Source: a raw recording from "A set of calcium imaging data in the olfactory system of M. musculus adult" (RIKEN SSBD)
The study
The authors use in vivo two-photon GCaMP imaging in adult mice to record sensory neurons, their axon terminals in olfactory bulb glomeruli, and mitral/tufted cells, comparing activity during nasal airflow (natural breathing, artificial sniffing or continuous flow) and during odors at several dilutions.

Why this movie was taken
It is one of a series testing different odors; files labelled amyl acetate and valeraldehyde at 1:1000 have matching captions. This one is benzaldehyde 1:1000 (inferred from the label 'Bz1000') in an anesthetized mouse. GCaMP6f (brighter when calcium rises) is in mitral/tufted cells; that these are dendrites in glomeruli is inferred. Both panels show the same 509 x 32 µm strip, 0.66 µm per pixel. Top: smoothed gray fluorescence. Bottom: blurred dF/F against the mean of 1-6 s (black no change, red +30%, yellow +80%, white +150% or more, blue -25%, cyan -50%). There are 478 frames, 0.084 s apart, each the mean of 2 scans, covering 0.0-39.9 s. Stimulus times are unknown, no breathing trace is supplied, and the airflow condition of this file is not stated. Detector offset is not subtracted, and motion and bleaching are not corrected, so slow drifts or shifts can look like signal.

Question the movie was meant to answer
Does mitral/tufted cell fluorescence change during a recording with benzaldehyde, and if so when, where along the strip, in which direction and with what time pattern?

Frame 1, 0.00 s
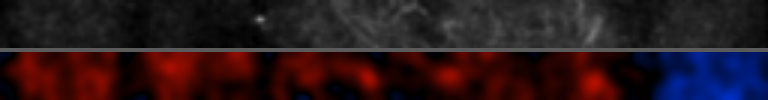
Mitral and tufted cells, the output neurons of the olfactory bulb, are probably being seen here through their apical dendrites. Each principal cell typically sends one tuft into a single glomerulus, where axons of sensory neurons sharing one odorant receptor excite it with glutamate and local interneurons restrain it. Depolarization and spiking admit calcium, which brightens GCaMP6f, although the sensor outlasts the spikes by hundreds of milliseconds. From other work, nasal airflow alone can pace these cells, because sensory neurons respond to mechanical stimulation as well as odor. Benzaldehyde should therefore excite, suppress or retime particular glomerular territories against an already active background.

At this moment the network is probably in ongoing, pre-odor activity, though the stimulus time is unknown. Fine processes fill the brighter middle neuropil, while darker gaps separate it from dimmer patches that may be neighbouring glomeruli. Most territories sit modestly above their own 1–6 s mean, but the patch at one end, beyond the brightest fibres and a dark gap, sits clearly below its mean. That split suggests the territories are not in step, perhaps at different phases of a breathing-linked rhythm. One frame cannot establish a rhythm, and tissue movement or early bleaching could contribute.

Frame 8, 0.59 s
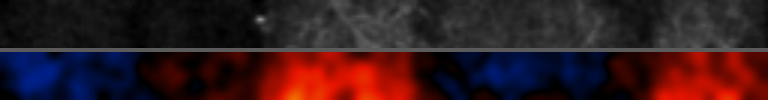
Two glomerular territories have just fired together while their neighbours fell quiet. The tufts of the middle territory, next to the compact bright spot, brighten to about 25% above their mean, with patches near 35%, and those of the end territory to about 20%, almost all of it in the last 84 ms. A smaller joint pulse, about 10% or less, came a third of a second earlier. The fibre-rich territory lying between them stays just below its mean, as does the far opposite end. Both of these had declined gradually over the preceding half second.

A fast rise and slow fall are what a burst of spikes followed by calcium clearance and GCaMP6f decay would give. The quiet territories therefore need not be inhibited; they may be between bursts, below a mean that includes their peaks. The end patch had already climbed from its trough to its mean by about 0.17 s, which makes bleaching an unlikely cause of its earlier dimness.

Abrupt, territory-wide rises suggest shared sensory drive within each glomerulus, reinforced, as known elsewhere, by dendritic glutamate and gap junctions. Breathing, usually 2-4 Hz under anesthesia (PMC7378796), is a plausible pacemaker for pulses this far apart, but they must recur to show that.

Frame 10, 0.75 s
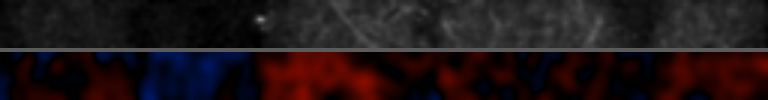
The burst is already ending in the two territories that fired together, while their quiet neighbours recover slightly later. The middle and end tufts fall from roughly 20-25% above their means to about 6-9% within 0.17 s, without a second rise. Such a synchronous fall suggests that the drive was brief: spiking probably stopped, calcium was pumped out or buffered, and GCaMP6f released it.

The fibre-rich territory between them climbs from below its mean to about 7% above it one frame after their peak, then settles near its mean. The far opposite end, still low at that point, reaches its mean a frame later. These slightly staggered rises fit glomeruli driven in the same cycle with small delays, and weaken the idea of sustained inhibition there. They are small, however, and fibres sharpen in the gray image, so a breathing-linked focus shift could contribute. The dip in the dim gap is less reliable because its baseline is so low.

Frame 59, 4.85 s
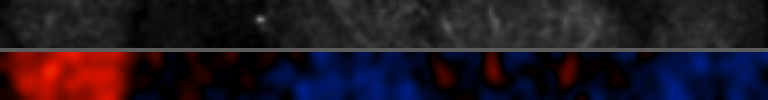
The territories keep firing in separate bursts, so ongoing activity, not a single event, now looks established. The middle, end and far opposite tufts pulse together near 0.9-1.0 s, by 10-17%. The fibre-rich tufts then reach about 30% above their mean at 2.01 s, with weaker rises in the middle and end territories. The far opposite tufts fire again at 2.76 s, at about 14%, while the fibre-rich and middle tufts are below their means, and now reach about 22%, their largest burst so far, while the middle and end tufts are low.

This burst fills its territory and stops at the dark gap, as expected if one glomerulus's tufts share sensory input; a focus shift should not respect that border so cleanly. The slender rises in the fibre-rich territory follow its fibres and could be partly movement.

The far bursts last about a third of a second but come about 2 s apart, several breaths at the 2-4 Hz usual under anesthesia (PMC7378796). So a fixed phase of each breath cannot explain the alternation; more probably each glomerulus fires strongly only on some cycles, depending on receptor input and local inhibition. Nothing here requires odor: these moments fall within the 1-6 s reference window, probably before stimulation.

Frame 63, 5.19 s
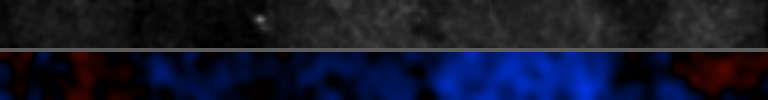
The far opposite territory's burst ends, and only weak pulses follow elsewhere. Its tufts stay near 20% above their mean until about 4.94 s, then fall smoothly to near their mean by 5.19 s, probably as spiking stops and calcium is cleared, with sensor decay shaping the tail. The end tufts meanwhile go from about 7% below their mean at 4.94 s to about 7% above it at 5.10 s, and are already fading.

The middle territory joins only briefly at 5.02 s, at about 6%, with a slight rise in the dim gap. Pulses this small may be shared, breathing-linked input or movement, and they do not show activity being handed from one glomerulus to the next. The fibre-rich territory sinks steadily to roughly 14% below its mean. The loss spans its whole neuropil, which suggests falling calcium between bursts or local inhibition, though its fibres also blur, so a focus shift may add to it.

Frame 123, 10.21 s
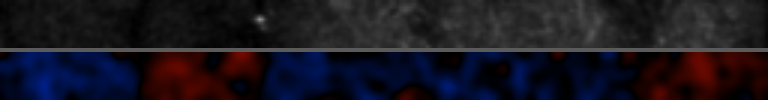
Each glomerulus keeps firing occasional bursts as strong as before, and nothing here yet looks like an odor response. The fibre-rich tufts reach about 22% above their mean at 5.77 s. The end tufts follow at about 16% at 6.77 s. The end and fibre-rich tufts then fire together at 8.78 s, both near 21-23%, and the middle and fibre-rich tufts together at 9.20 s, both near 17%. Each burst fades within a few tenths of a second, as brief excitation followed by calcium clearance would. The partners change from burst to burst, so no fixed order or pairing links the glomeruli. An odor response would more likely be stronger, lasting or repeatedly time-locked.

The dim gap now probably deserves to be treated as a weakly labelled glomerulus: its small rise stops sharply at both borders, and it joins the end tufts now, each about 6% above its mean. Its low baseline makes percentages less reliable.

The slender rises at 9.37 s follow fibres as the joint burst of 9.20 s fades, so some movement is possible.

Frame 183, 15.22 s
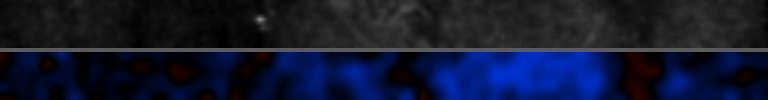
The middle, end and far opposite tufts continue brief spontaneous bursts, while the fibre-rich territory stays mostly below its mean. The end tufts give the largest burst, about 22% above their mean at 10.87 s, and fire again at about 15% at 12.54 and 12.87 s. The far opposite tufts rise to about 14% at 12.96 s. The middle tufts reach only 10-17%, at 12.54, 13.55 and 14.21 s, and are about 7% below their mean now. At 12.71 s part of their rise follows fibres, so movement may contribute, but at 13.55 s it fills the neuropil and ends near the border with the fibre-rich territory, which better fits raised dendritic calcium. These are several short bursts, not a sustained rise.

The fibre-rich tufts average about 7% below their mean over these seconds and now sit about 15% below it across the whole territory. Falling drive or inhibition by local interneurons could do this. A similar dip occurred at 5.19 s, also with blurred fibres, so focus, and now bleaching, remain possible.

The middle bursts are smaller than the one at 0.59 s, so they give no sign of an odor response.

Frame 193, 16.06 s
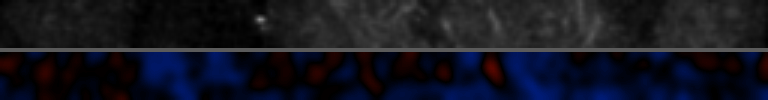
The middle territory's tufts fire in brief, weak pulses, and a fast shared rhythm now looks probable. They reach about 10% above their mean at 15.55 s, drop to about 6% below it at 15.81 s, return to about 11% at 15.89 s and are back at it now. The two pulses are a third of a second apart. Over the recording so far, the middle, fibre-rich and end tufts and the dim gap all carry a small rhythm of about 2.9 cycles per second, nearly in step, superimposed on slower bursts that each glomerulus fires on its own. Anesthetized rodents breathe at 2-4 Hz (PMC7378796), so breathing probably sets it, through airflow-driven input, tissue movement or both. Both pulses fill neuropil rather than following fibres, and their fall within 0.17 s is no faster than that of the 0.59 s burst.

The fibre-rich territory's dip at 15.22 s now looks less like steady inhibition. It nearly disappears at 15.47-15.55 s, returns to about 14% below the mean, then nearly disappears again by 15.89 s, in time with the middle pulses. Its fibres sharpen each time. Labelled processes that brighten would stand out in this way, and sideways movement is only a few tenths of a micrometre, but a change of depth cannot be excluded.

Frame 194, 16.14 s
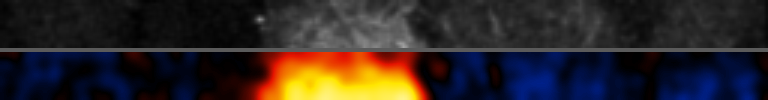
The middle glomerulus has just been strongly and selectively excited, making this the first convincing candidate for a benzaldehyde response. Its tufts go from their mean to about 65% above it on average within one frame, and to about 100% along one long edge, at least twice any earlier burst, and their fine branches now stand out. The rise spans about 100 µm, a typical glomerular width, and stops sharply at the fibre-rich border, so movement is a poor explanation.

Many tufts probably received a synchronous volley from sensory neurons sharing one receptor, amplified by dendritic glutamate and coupling, and calcium entered with their spikes. The end tufts do not join, unlike in some earlier bursts. Neighbours stay slightly below their means, no lower than before, so lateral inhibition is not shown.

The rise weakens steadily toward the other long edge, to about 30%, perhaps because those lines were scanned before the burst developed. In two recordings of the same field with other odors, responses also begin at about 16.0 s, so odor probably reaches the nose near this time. Odor is therefore the likely cause here, although this file carries no stimulus record; persistence or repetition would help.

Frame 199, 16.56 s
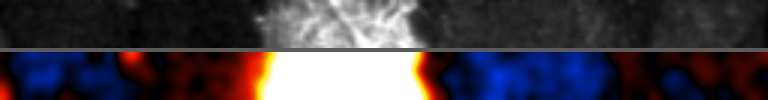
The middle glomerulus is now being driven in repeated volleys, which strengthens the case for an odor response. Its tufts exceed 150% above their mean by 16.22 s, ease to roughly 80-130% by 16.48 s as calcium clears and GCaMP6f decays, then surge past 150% again by 16.56 s. The second volley arrives before the first has decayed, so calcium stays high. The gap of about a third of a second matches the weak rhythm seen before the response, as expected if breathing carries odor to the sensory neurons, though two pulses alone cannot prove it. The branches brighten in place, which argues against movement.

The dim gap rises by 5-7% with both pulses, perhaps from light scattered by its bright neighbour onto its low baseline. A small process at the border between the dim gap and the far opposite territory brightens with them too, so it may carry the same input. The end tufts peak later, near 7-8% at 16.31-16.39 s, within their spontaneous range. The fibre-rich and far opposite tufts sink to about 11% below their means; lateral inhibition is possible, but similar dips preceded this response.

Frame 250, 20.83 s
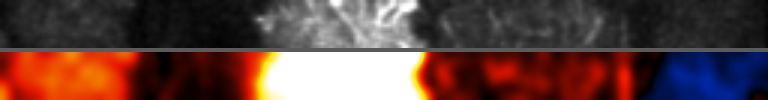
The middle glomerulus sustains its excitation by firing on almost every cycle, as expected if each breath delivers benzaldehyde to sensory neurons that share its receptor. The dF/F scale is saturated, but the gray brightness shows a pulse every 0.33-0.42 s, with calcium only partly cleared between pulses. By extrapolation from that brightness, peaks fall from about 340% above the mean at 16.9 s to 230-300% near 20 s, so drive eases, probably through receptor adaptation or presynaptic inhibition.

The fibre-rich tufts are recruited too: from 16.97 s they pulse to about 20-27%, trailing the middle pulses by about 0.1 s. That lag argues against scattered light and movement shared with the middle territory, so a weak odor-driven response is likely. The end tufts fire once more at 17.1 s, at about 20%, then stay about 7% below their mean from 18.2 s with no burst of 7% or more. Their longest such silence earlier was 1.6 s, which favors lost input or lateral inhibition.

The far opposite tufts jump to about 41% at 20.83 s, nearly twice their largest earlier burst. A thin process between the fibre-rich and end territories brightens slowly to about 35% by 18.3 s and stays high, while another beyond the far territory reaches 80-100% by 17.8 s. So single processes of other cells probably respond as well.

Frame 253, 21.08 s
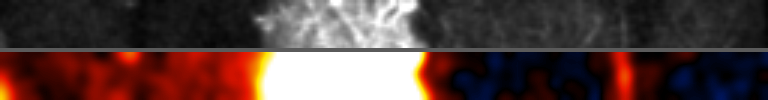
The middle glomerulus completes another cycle of drive and recovery. Its tufts fall from about 200% to 150% above their mean at 20.91 s, dropping lowest in the part nearer the dim gap, then rebuild to roughly 270% by 21.07 s, while the branches brighten again in place. Calcium clearance and GCaMP6f decay probably produce the dip, and renewed sensory input and spiking the recovery, as in each preceding cycle of about 0.35 s.

The far opposite tufts fall smoothly from about 41% to roughly 11% within 0.25 s, so their burst ends as the middle glomerulus recovers. A decline this smooth resembles that of their earlier spontaneous bursts and needs no inhibition.

The dim gap climbs to about 18%, in step with the middle pulses and strongest beside the middle glomerulus, so scattered light remains as likely as its own weak response. The end tufts recover partway, from about 10% to 2% below their mean, but without a burst. The fibre-rich tufts drop from about 13% above their mean to just below it, between two of their own pulses; fibres soften as they do, so focus may contribute.

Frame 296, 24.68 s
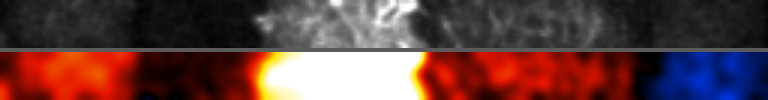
The middle glomerulus is still being driven in pulses, now for more than 8 s, which fits a continuing benzaldehyde response. The volleys keep coming about 0.35 s apart. Peaks have leveled off near 220-280% above the mean, by extrapolation, and troughs near 140-155%, lowest in the half nearer the dim gap. Input and clearance have probably reached a balance, after the early easing.

The far opposite tufts now look different from their earlier brief bursts: they never return to their mean, fluctuating between about 12 and 34% above it, while no burst before 16 s exceeded 22%. This slow build-up is absent in two recordings of the same field with other odors, so weak, gradually facilitating drive by benzaldehyde is plausible; glutamate input to mitral/tufted tufts can build slowly in this way (PMC8059884).

The end tufts stay about 5-13% below their mean, at best reaching it, and have not fired a clear burst since 17.1 s. Suppression during the odor is therefore likely, through lateral inhibition or reduced sensory input.

The fibre-rich tufts pulse repeatedly, to 25-32% at 21.5, 21.8 and 23.2 s and about 21% now, with lulls between. Their rise fills the territory, which fits recurring odor-driven bursts better than movement.

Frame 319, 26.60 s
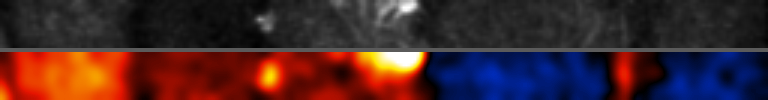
The middle glomerulus has lost its strong drive, probably because benzaldehyde delivery ended after roughly 10 s of response. Its last volley peaks at 25.92 s, and no new one follows when the next is due. Its tufts then fall to about 85% above their mean by 26.25 s and roughly 20-30% by 26.60 s, losing about two thirds of their excess every 0.3-0.4 s. Responses to two other odors in the same field also begin to end at about 26 s. A fall this broad suggests spiking stopped across the glomerulus, leaving calcium clearance and GCaMP6f decay; gradual adaptation fits less well. The branches nearest the fibre-rich border remain near 150%, and the compact spot near 80%. Thicker processes may clear calcium more slowly, or their cells may still be firing.

The far opposite tufts climb to about 43% as the middle response collapses, above anything they did before 20 s. Benzaldehyde may have left a slow response there, or the loss of the middle drive may have released it. The dim gap sinks to its mean at 26.4 s, then pulses to about 15% without the middle volleys, so it has activity of its own besides any scattered light.

The fibre-rich tufts fire to about 29% at 24.9 s, then sink to about 11% below their mean as the odor response ends. The end tufts remain about 9% below theirs without a burst, so their suppression has outlasted the middle drive by at least half a second.

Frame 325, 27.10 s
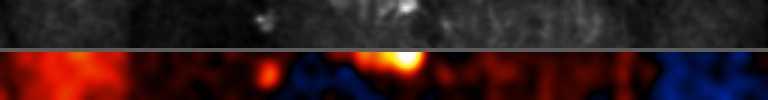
The middle glomerulus has mostly returned to rest, which supports an end to its strong drive. Its tufts pass from about 20-30% above their mean to near it by 27.10 s, slightly below it in places, without a new volley, as expected when spiking stops and calcium is cleared. The compact spot falls more slowly, from about 80% to 45%. The branches at the fibre-rich border still reach about 150% at their core, but their bright area shrinks and they dim in the gray image. Slow clearance in thick processes now looks likelier than renewed firing, though saturation hides their peak.

The fibre-rich tufts stay about 10% below their mean until 26.85 s, then reach about 11% above it by 27.02 s. So broad a rise suggests a burst, but sharper fibres mean focus may contribute; release from inhibition is possible but unproven.

The far opposite tufts dip, reach about 48% at 26.93 s, then ease to about 27%. The pulse rides on a raised level, as if breathing-linked input continues there without the middle glomerulus. The end tufts rise from about 13% below their mean to 3% below it, still without a burst.

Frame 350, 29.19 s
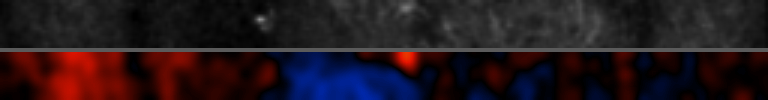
The middle glomerulus has passed from strong excitation into a quiet state with no bursts. Its tufts average only 5-8% below their mean, about 10-15% in the lowest parts, which is within their troughs before the odor, so a true after-suppression is not shown. Receptor adaptation, lingering local inhibition or after-hyperpolarization could each keep it quiet, though bleaching may contribute.

The border branches decay smoothly, from about 125% on average to 25-35% over 2 s, without a second rise, which strengthens slow calcium clearance in thick processes over renewed firing. The thin process between the fibre-rich and end territories fades more slowly still.

The far opposite tufts are now the most active, pulsing to about 50% at 27.50, 27.92 and 28.76 s, more than twice their largest burst before the odor, then drop to about 15% by 29.19 s. A response that outlasts the odor and returns slowly is known for glutamate input to these tufts (PMC8059884); release from inhibition could do the same.

The end tufts fire to about 23% at 27.67 s, their first clear burst in over 10 s. Its return after the middle response ended strengthens odor-linked suppression over bleaching. The fibre-rich tufts fluctuate within about 10% of their mean, sharper when higher, so calcium and focus are hard to separate there.

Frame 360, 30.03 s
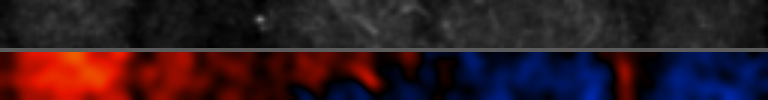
The far opposite tufts are being driven again, so their drop at 29.19 s was a trough rather than the end of their activity. They climb over about half a second from roughly 10% to 35% above their mean at 29.76 s, then stay near 30% through 30.03 s. The rise fills the neuropil and stops at the dark gap, which favors dendritic calcium over movement. Closely spaced volleys probably rebuild calcium before GCaMP6f decays. This level is still above their largest burst before the odor, so a slow after-effect of benzaldehyde or of the network response remains likely, with breathing-linked input shaping the pulses.

The end tufts sink to about 10-13% below their mean as the far ones rise, within their ordinary troughs.

The middle tufts stay about 5-8% below their mean until 29.85 s, then average about 5% above it, with parts at 15-20%. Spontaneous bursts may be returning, but the rise partly follows a newly sharp oblique fibre, so movement is equally plausible. The border branches have almost finished decaying, and the fibre-rich tufts stay within 10% of their mean.

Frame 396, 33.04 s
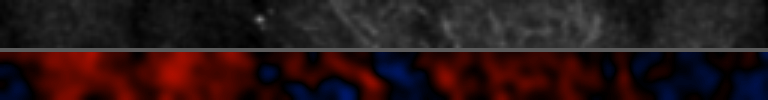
The far opposite glomerulus is losing its prolonged excitation in steps. Its tufts pulse to about 28-32% above their mean at 30.5-30.8 s, dip to about 11% at 31.02 s, rise again to about 40% at 31.27 s and 30% at 32.3-32.9 s, then fall to about 9% now. Weaker or sparser volleys between periods of calcium clearance would explain this. The pulses still exceed any burst before the odor.

The end tufts fire to about 24% at 30.77 s, so their spontaneous bursts are back. The dim gap pulses throughout, to about 20%, partly with the far tufts, but is low at 32.02 s and more active than they are now. With the middle tufts quiet, that supports its being a weakly labelled glomerulus with its own input. In recordings of the same field with other odors it responds strongly by itself.

The middle tufts show only a brief rise, to about 13% at 31.35 s, and otherwise stay within 10% of their mean, so the quiet state is not steady suppression, and irreversible bleaching cannot explain it. Their rises favour oblique fibres, so focus contributes. The border branches have nearly finished decaying. No strong response recurs, consistent with benzaldehyde remaining absent.

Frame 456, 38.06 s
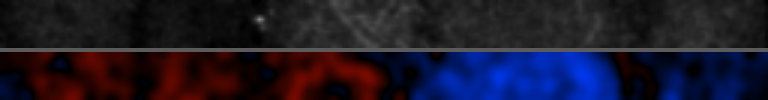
The glomeruli have settled back toward weak, separate background bursts, with no strong middle response. The end tufts rise to about 11% above their mean at 34.69 and 35.03 s and 16-18% at 36.45 and 36.78 s, falling below it after each, as expected for brief bursts followed by calcium clearance. Fine branches appear with these rises, as they would if labelled processes brighten, though focus could add to it.

The dim gap strengthens its case as a separate glomerulus: it is near its mean at 35.53 s while the far opposite tufts remain about 9% above theirs, jumps to about 24% at 35.78 s and again at 37.45 s, and leads the far tufts at 36.37 s. The far tufts still reach about 26% at 35.95 s, but their raised level is fading.

The fibre-rich tufts fall from about 7% above their mean to about 15% below it by 38.06 s, with brief recoveries, one of about 11% at 35.78 s. The loss fills their territory as fibres blur, so a focus shift, less drive or inhibition could each contribute; bleaching alone is too gradual. The middle tufts' strongest rise, about 16% at 35.61 s, follows a sharpened oblique fibre, so movement may contribute.

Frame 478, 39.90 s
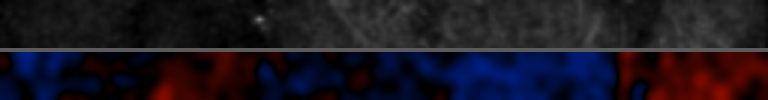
The glomeruli end the recording in weak background activity. The far opposite tufts go from about 7% below their mean at 38.37 s to about 19% above it at 38.71 s, then fall back below it by 39.57 s, their first return to rest since about 20 s. The end tufts dip about 12% and rise to about 9% at 39.88 s, so the two remain independent. The dim gap joins the far tufts near 38.6 s but leads at 39.46-39.54 s, best explained by its own glomerular input. The fibre-rich tufts stay 1-14% below their mean. The middle tufts' brief rise at 38.96 s partly follows an oblique fibre.

Overall, one glomerulus was driven for about 10 s in pulses of roughly 2.9 per second, at a breathing-like rhythm that was already weakly present, and the response did not return. Its timing matches the responses to other odors in the same field, so benzaldehyde is the probable cause. The fibre-rich tufts were weakly recruited. The far opposite tufts were excited slowly, beyond their spontaneous range, and for longer than the odor. The end tufts fell silent for about 10 s, so suppression is likely, although one trial cannot tell lateral inhibition from reduced sensory input. Stimulus and breathing records would be needed to settle these points.

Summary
Mitral and tufted cells probably extend the dendritic tufts seen here, where sensory axons sharing one receptor excite them and local interneurons restrain them. Spiking admits calcium, which brightens GCaMP6f. From 0 to 16 s, glomerular territories fired brief bursts, at most about 30% above their means, each largely on its own schedule. Beneath them ran a small rhythm of about 2.9 cycles per second, nearly in step in most territories and within the 2-4 Hz of anesthetized breathing (PMC7378796). At 16.14 s the middle glomerulus was abruptly excited. It then pulsed about every 0.35 s until 25.9 s, easing from roughly 340% to 240% by extrapolation from the gray brightness. Repeated sensory volleys probably rebuilt its calcium before clearance finished. Its tufts then fell to near their mean by 27.10 s, while branches at one border decayed until about 29-30 s. The fibre-rich tufts were weakly recruited, pulsing to 20-32% between 17 and 25 s. The far opposite tufts built up slowly to about 50% by 27-29 s and faded by about 38 s. The end tufts gave no clear burst from 17.2 to 27.6 s.

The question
Yes, fluorescence changes in time with the probable odor. The middle glomerulus, about 100 µm wide, rises from its mean at 16.06 s to about 65% at 16.14 s and past 150% by 16.22 s, pulses for about 10 s and collapses over 26.0-27.1 s. In two recordings of the same field with other odors, responses begin at about 16.0 s and begin to end at about 26 s. That makes benzaldehyde the likely cause, though this file has no stimulus or breathing record. Excitation is strong and immediate in the middle, weak and pulsed in the fibre-rich territory, and slow and lasting in the far one. The end territory goes the other way: it averages about 6% below its mean and loses its bursts, after never being quiet for more than 1.6 s before. Its bursts return at 27.67 s, so suppression is likely, although focus may contribute to the lower level.

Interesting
1. The far opposite glomerulus reaches about 50% after the middle response has collapsed, more than twice its largest burst before the odor (22%). It does not rise in the two recordings with other odors. Slowly building or outlasting glutamate input is known in these tufts (PMC8059884); release from inhibition is another possibility. I am confident of the size and timing, not the cause. Repeated trials with clean air, several dilutions and a breathing trace would separate these.

2. The end glomerulus falls silent during the odor. Lateral inhibition is one explanation, but suppressed mitral/tufted calcium usually accompanies reduced glutamate input (PMC8059884), and strong lateral inhibition is scarce (PMC6367436). My confidence in the silence is fairly high for one trial, in its mechanism low. Imaging sensory axon terminals of the same glomerulus, with local GABA-receptor block, would test it.

3. Branches at the middle glomerulus's border are still near 150% at their core at 27.10 s, when most of its tufts are at rest, and decay with a time constant of about 1.3 s, against 0.3-0.4 s for the tufts. Thick dendrites may clear calcium slowly, or one cell may keep firing. The lag is clear, its cause uncertain. Sparse labelling with electrical recording of that cell would test this.

